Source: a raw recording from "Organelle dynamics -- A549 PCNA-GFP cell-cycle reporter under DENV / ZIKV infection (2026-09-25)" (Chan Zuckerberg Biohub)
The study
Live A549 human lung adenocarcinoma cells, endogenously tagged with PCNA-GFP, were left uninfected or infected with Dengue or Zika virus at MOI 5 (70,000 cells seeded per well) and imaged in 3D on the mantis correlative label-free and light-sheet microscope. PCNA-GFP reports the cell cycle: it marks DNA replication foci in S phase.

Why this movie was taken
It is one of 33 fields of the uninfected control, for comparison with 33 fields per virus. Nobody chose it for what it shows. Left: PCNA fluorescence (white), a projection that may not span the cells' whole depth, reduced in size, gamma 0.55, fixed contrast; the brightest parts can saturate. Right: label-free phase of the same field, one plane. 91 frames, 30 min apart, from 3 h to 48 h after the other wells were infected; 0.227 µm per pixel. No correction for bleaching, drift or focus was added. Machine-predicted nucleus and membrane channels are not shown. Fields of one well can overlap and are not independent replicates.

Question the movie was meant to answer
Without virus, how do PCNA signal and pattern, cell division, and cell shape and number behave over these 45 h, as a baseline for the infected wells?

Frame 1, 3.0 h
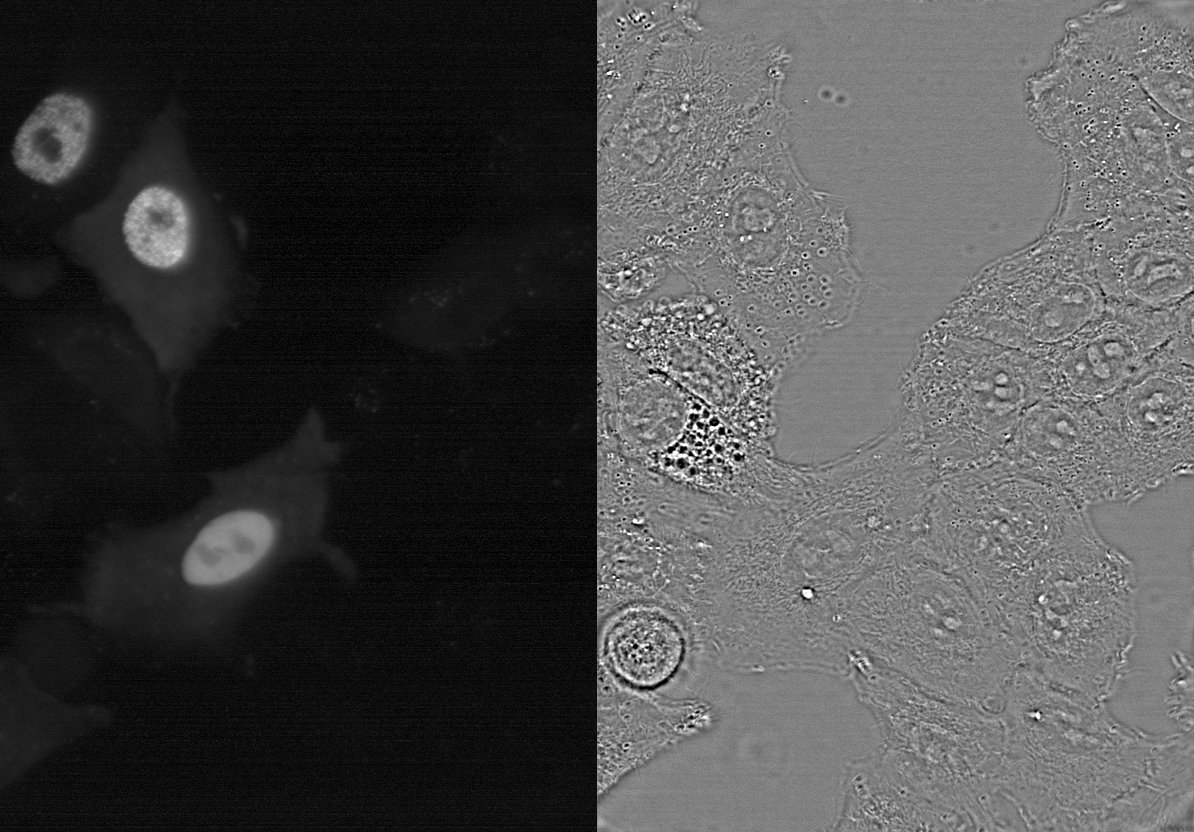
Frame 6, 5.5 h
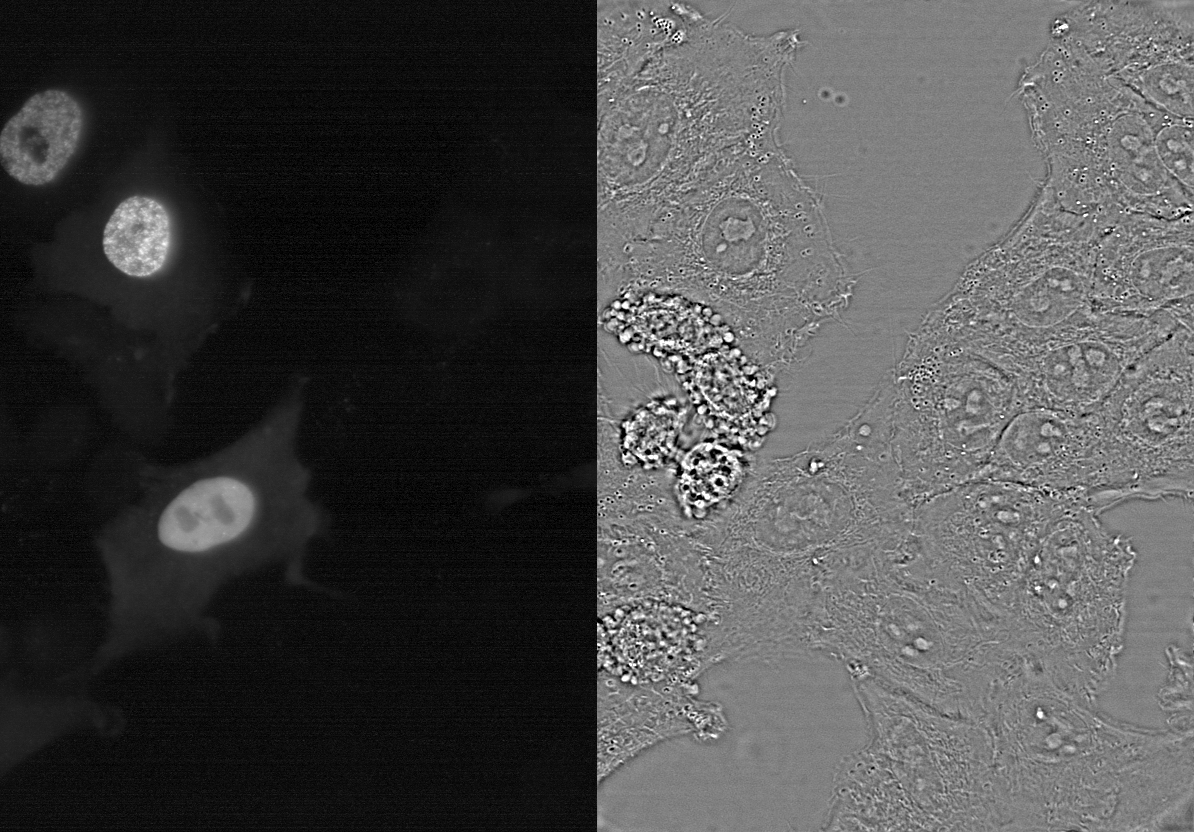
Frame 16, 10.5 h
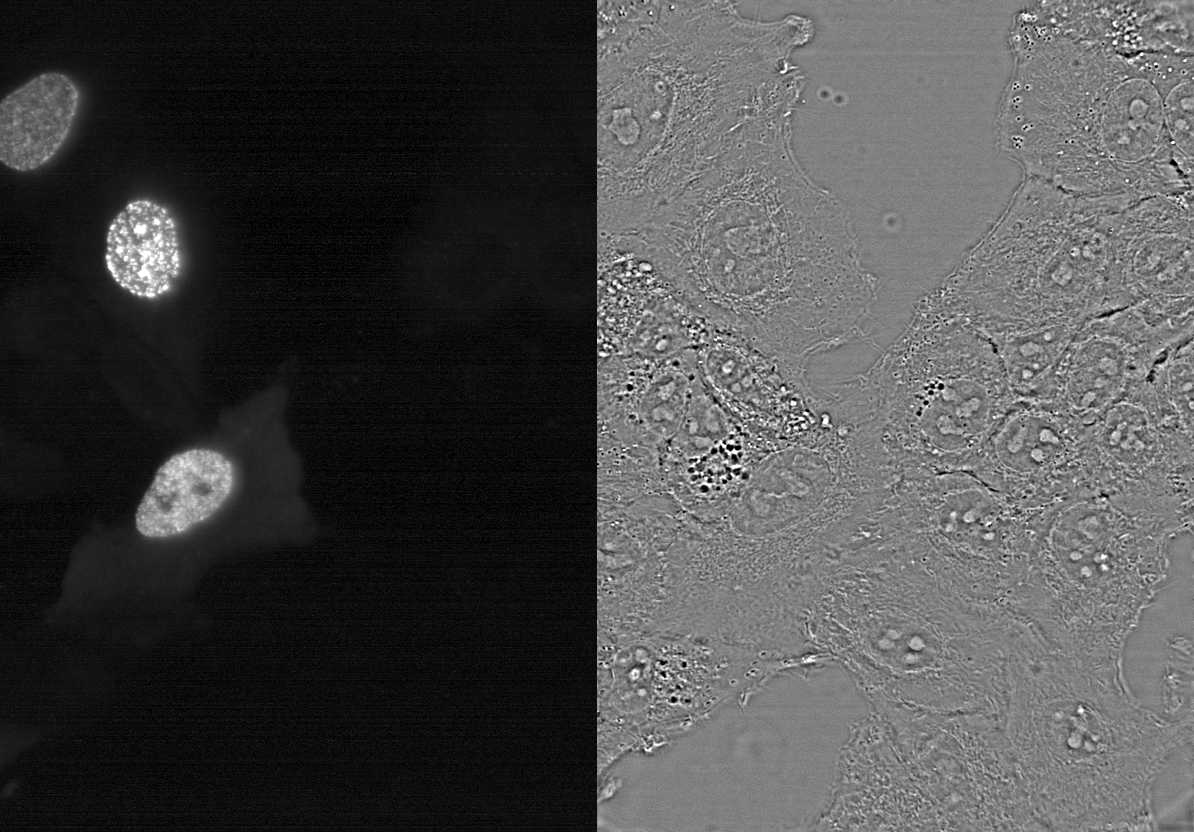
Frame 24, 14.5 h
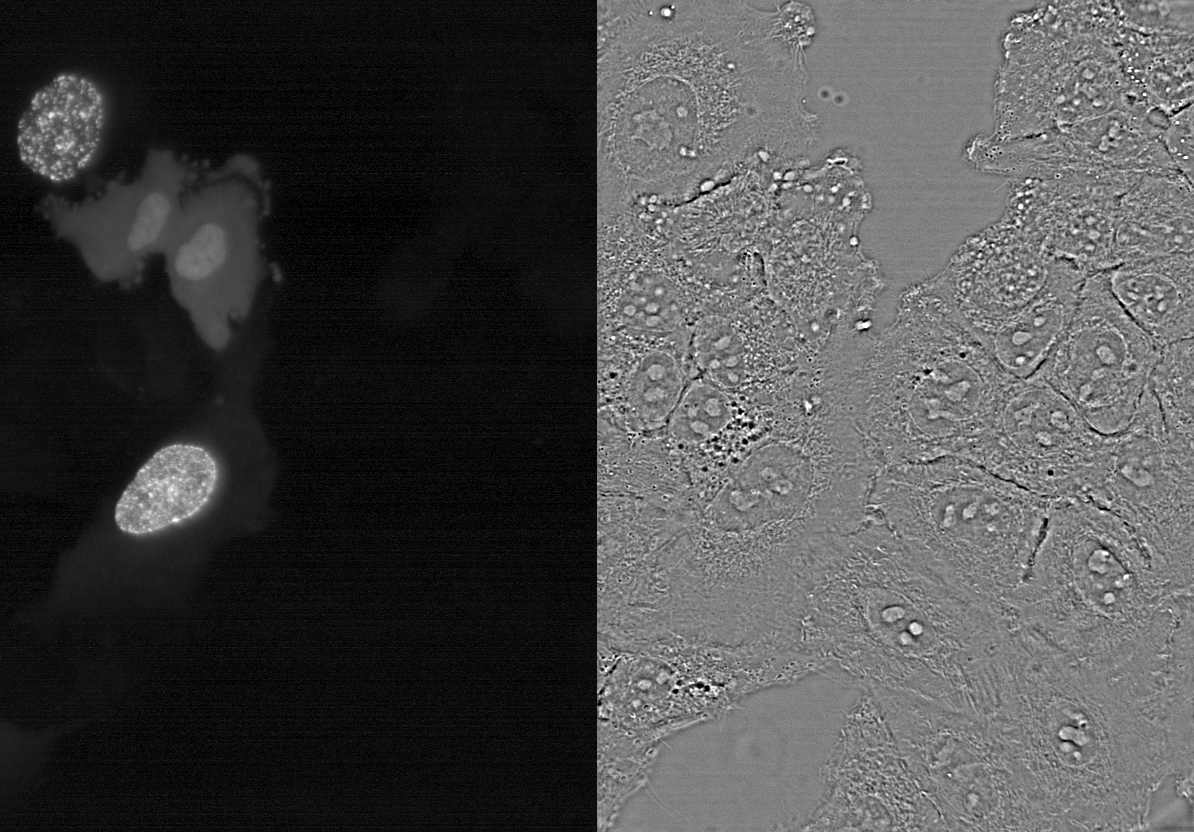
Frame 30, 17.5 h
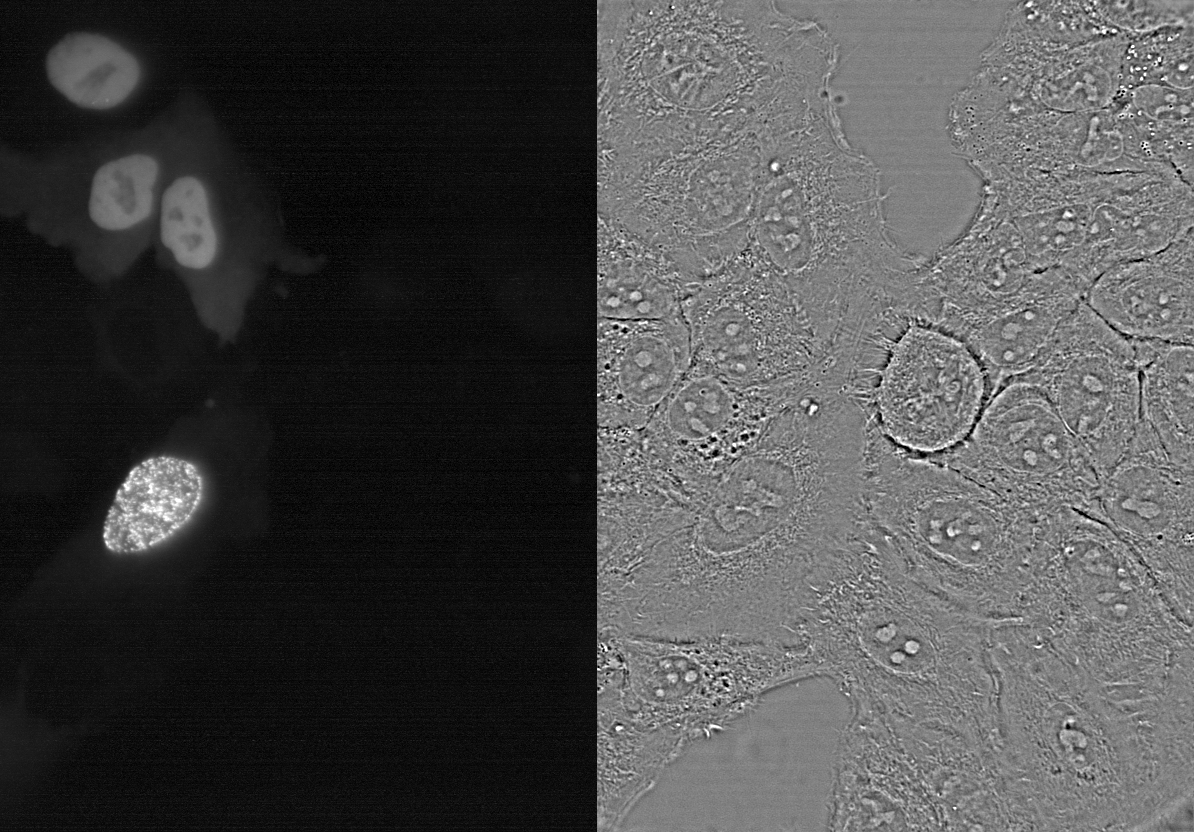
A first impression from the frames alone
A crescent-shaped, apparently anucleate body appears to cross the open gap like a crawling cytoplast. Seen: at 8.0 h a granular crescent lies in the gap beside the right margin in phase. At 9.0 h a similar crescent lies well across the gap toward the tagged cells and also gives a faint curved signal in the PCNA channel. It is gone by 10.5 h. It is smaller than a cell and shows no nucleus. Rough scaling from nuclear size puts the displacement at several nuclear diameters in an hour, much faster than the sheet edge. Known: motile lamellar fragments without nuclei exist in other cells, such as fish keratocytes. Inference: an edge cell may have shed a polarised cytoplast that crawled across and then fused, was taken up or broke apart. The notes do not mention it. Drifting debris, or two separate objects, is the main alternative.

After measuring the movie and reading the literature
Two ruffling cell edges, not one crawling fragment
The crescent that seemed to crawl across the gap is two separate crescents on opposite sides, each the ruffled rim of an attached cell's edge.

What could not be tested comes first: no actin or membrane label, no z-stack and no frames between the 30 min steps were available, so the mechanism of these crescents is inference. What can be tested is whether a free body crossed the gap, and the evidence says it did not.

The first reader saw a crescent by the right margin at 8.0 h, another near the left margin at 9.0 h, and joined them. The stills supplied skipped the frame between, and that frame has no crescent in the gap.

At full resolution each crescent is the folded rim of a cell edge: an untagged or dim cell on the right, the large tagged cell on the left. My first test of continuity used ground that was already cell, so I replaced it. A texture profile from open gap to cell body finds no bare strip behind the rim in any of three events, counting a third crescent on the left edge at frame 18: the lowest values are 5.9, 7.4 and 5.8 against at most 5.0 in open gap. The margin is slim in two of them. Rim and cell also form one component at every threshold. Known isolated bodies in two other movies separate under the same test, though not at every threshold, and a rounded cell in this movie did not separate at all.

The stronger evidence is what follows. Each rim flattens within half an hour, but its site stays textured: 4.4, 26.3, 11.0 at the first; 4.9, 44.9, 14.9 at the second; 4.4, 31.5, 10.1 at the third. A passing fragment would leave bare gap behind.

PCNA fits two parents. The second crescent is far above background (153.9e-4 against 25.4 +- 1.3), the first barely (40.1e-4 against 38.0 +- 0.7). The first falls in a blurred frame, where another cell's tail tip drops to 121 from 165-297; that narrows the difference without removing it. PCNA at the second site afterwards is no higher than in that blurred earlier frame, so it does not show persistence.

Similar ruffles recur on one edge cell in another field of the same well; I saw no clear case in sampled frames of two other movies, and no rate was counted.

Flat lamellipodial extension followed by peripheral ruffling is described in PC-3 cells, on a scale of minutes, so one-frame ruffles are expected at this sampling. The dataset record has no paper and does not discuss edges. The finding is ordinary edge motility linked across a skipped frame; its use is as a caution that thin lamellae nearly vanish in reduced phase stills.

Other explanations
(a) One cytoplast crawling across: under 1%. For: similar crescents one hour apart. Against: empty frame 12, both joined to a sheet, covered ground left at both sites, PCNA contrast differing 20-60 fold after the focus allowance.
(b) Two separate fragments abutting the margins: about 2%. For: no nucleus in either, and contact is not proof of cytoplasmic continuity in one plane. Against: no bare strip, persisting ground, recurrence on the same edge.
(c) Drifting debris: about 1%. For: one-frame appearance. Against: conforms to the cell edge, edge remains advanced.
(d) Focus, projection or display artefact: under 1%. Frame 11 is softer in both channels, but C2 and the third event fall in normal frames. Projection cannot make the phase crescents, which come from a single plane. Gamma and projection could alter how bright C2 looks, not that it is there. The apparent journey did come from excerpting: the stills supplied skipped frame 12.

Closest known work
Nearest opened: PMC4029798 (passages). In PC-3 cancer cells a lamellipodium extends parallel to the substratum, reaches full length 5-6 min after Rac1 activation, curls its leading edge into peripheral ruffling, and recedes when activation ends. Same: flat extension with a ruffled rim. Differs: induced by light, another cell line, and here the covered ground stays covered. Nothing is left that I would call new.
PMC8355319 (passages opened): ruffles collide and seal into macropinosomes in macrophages; relevant only to the untested pockets in C2.
PMC12341899 (not opened, abstract): locomotion of enucleated cells; the kind of event proposed, not what is seen.
PMC5392303 (not opened, abstract): A549 cytoplasts exposed to a proton microbeam; no match to this event.

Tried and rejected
Neck boxes: lay on already covered ground, withdrawn as evidence. Texture component test with sigma 3: too coarse, replaced by the finer test of a check, whose control on the rounded cell in main frame 1 failed. Edge ray toward C2: invalid values, not used. Cytoplasm box: fell on the nucleus, discarded; no ruffle-to-cytoplasm ratio is claimed. Lasting PCNA at the C2 site: not shown, since frame 11 reads as high as frame 14. '60-fold' PCNA difference: widened to 20-60 because frame 11 is blurred. Gap area over time shrinks through frames 8-19 but does not isolate the events.

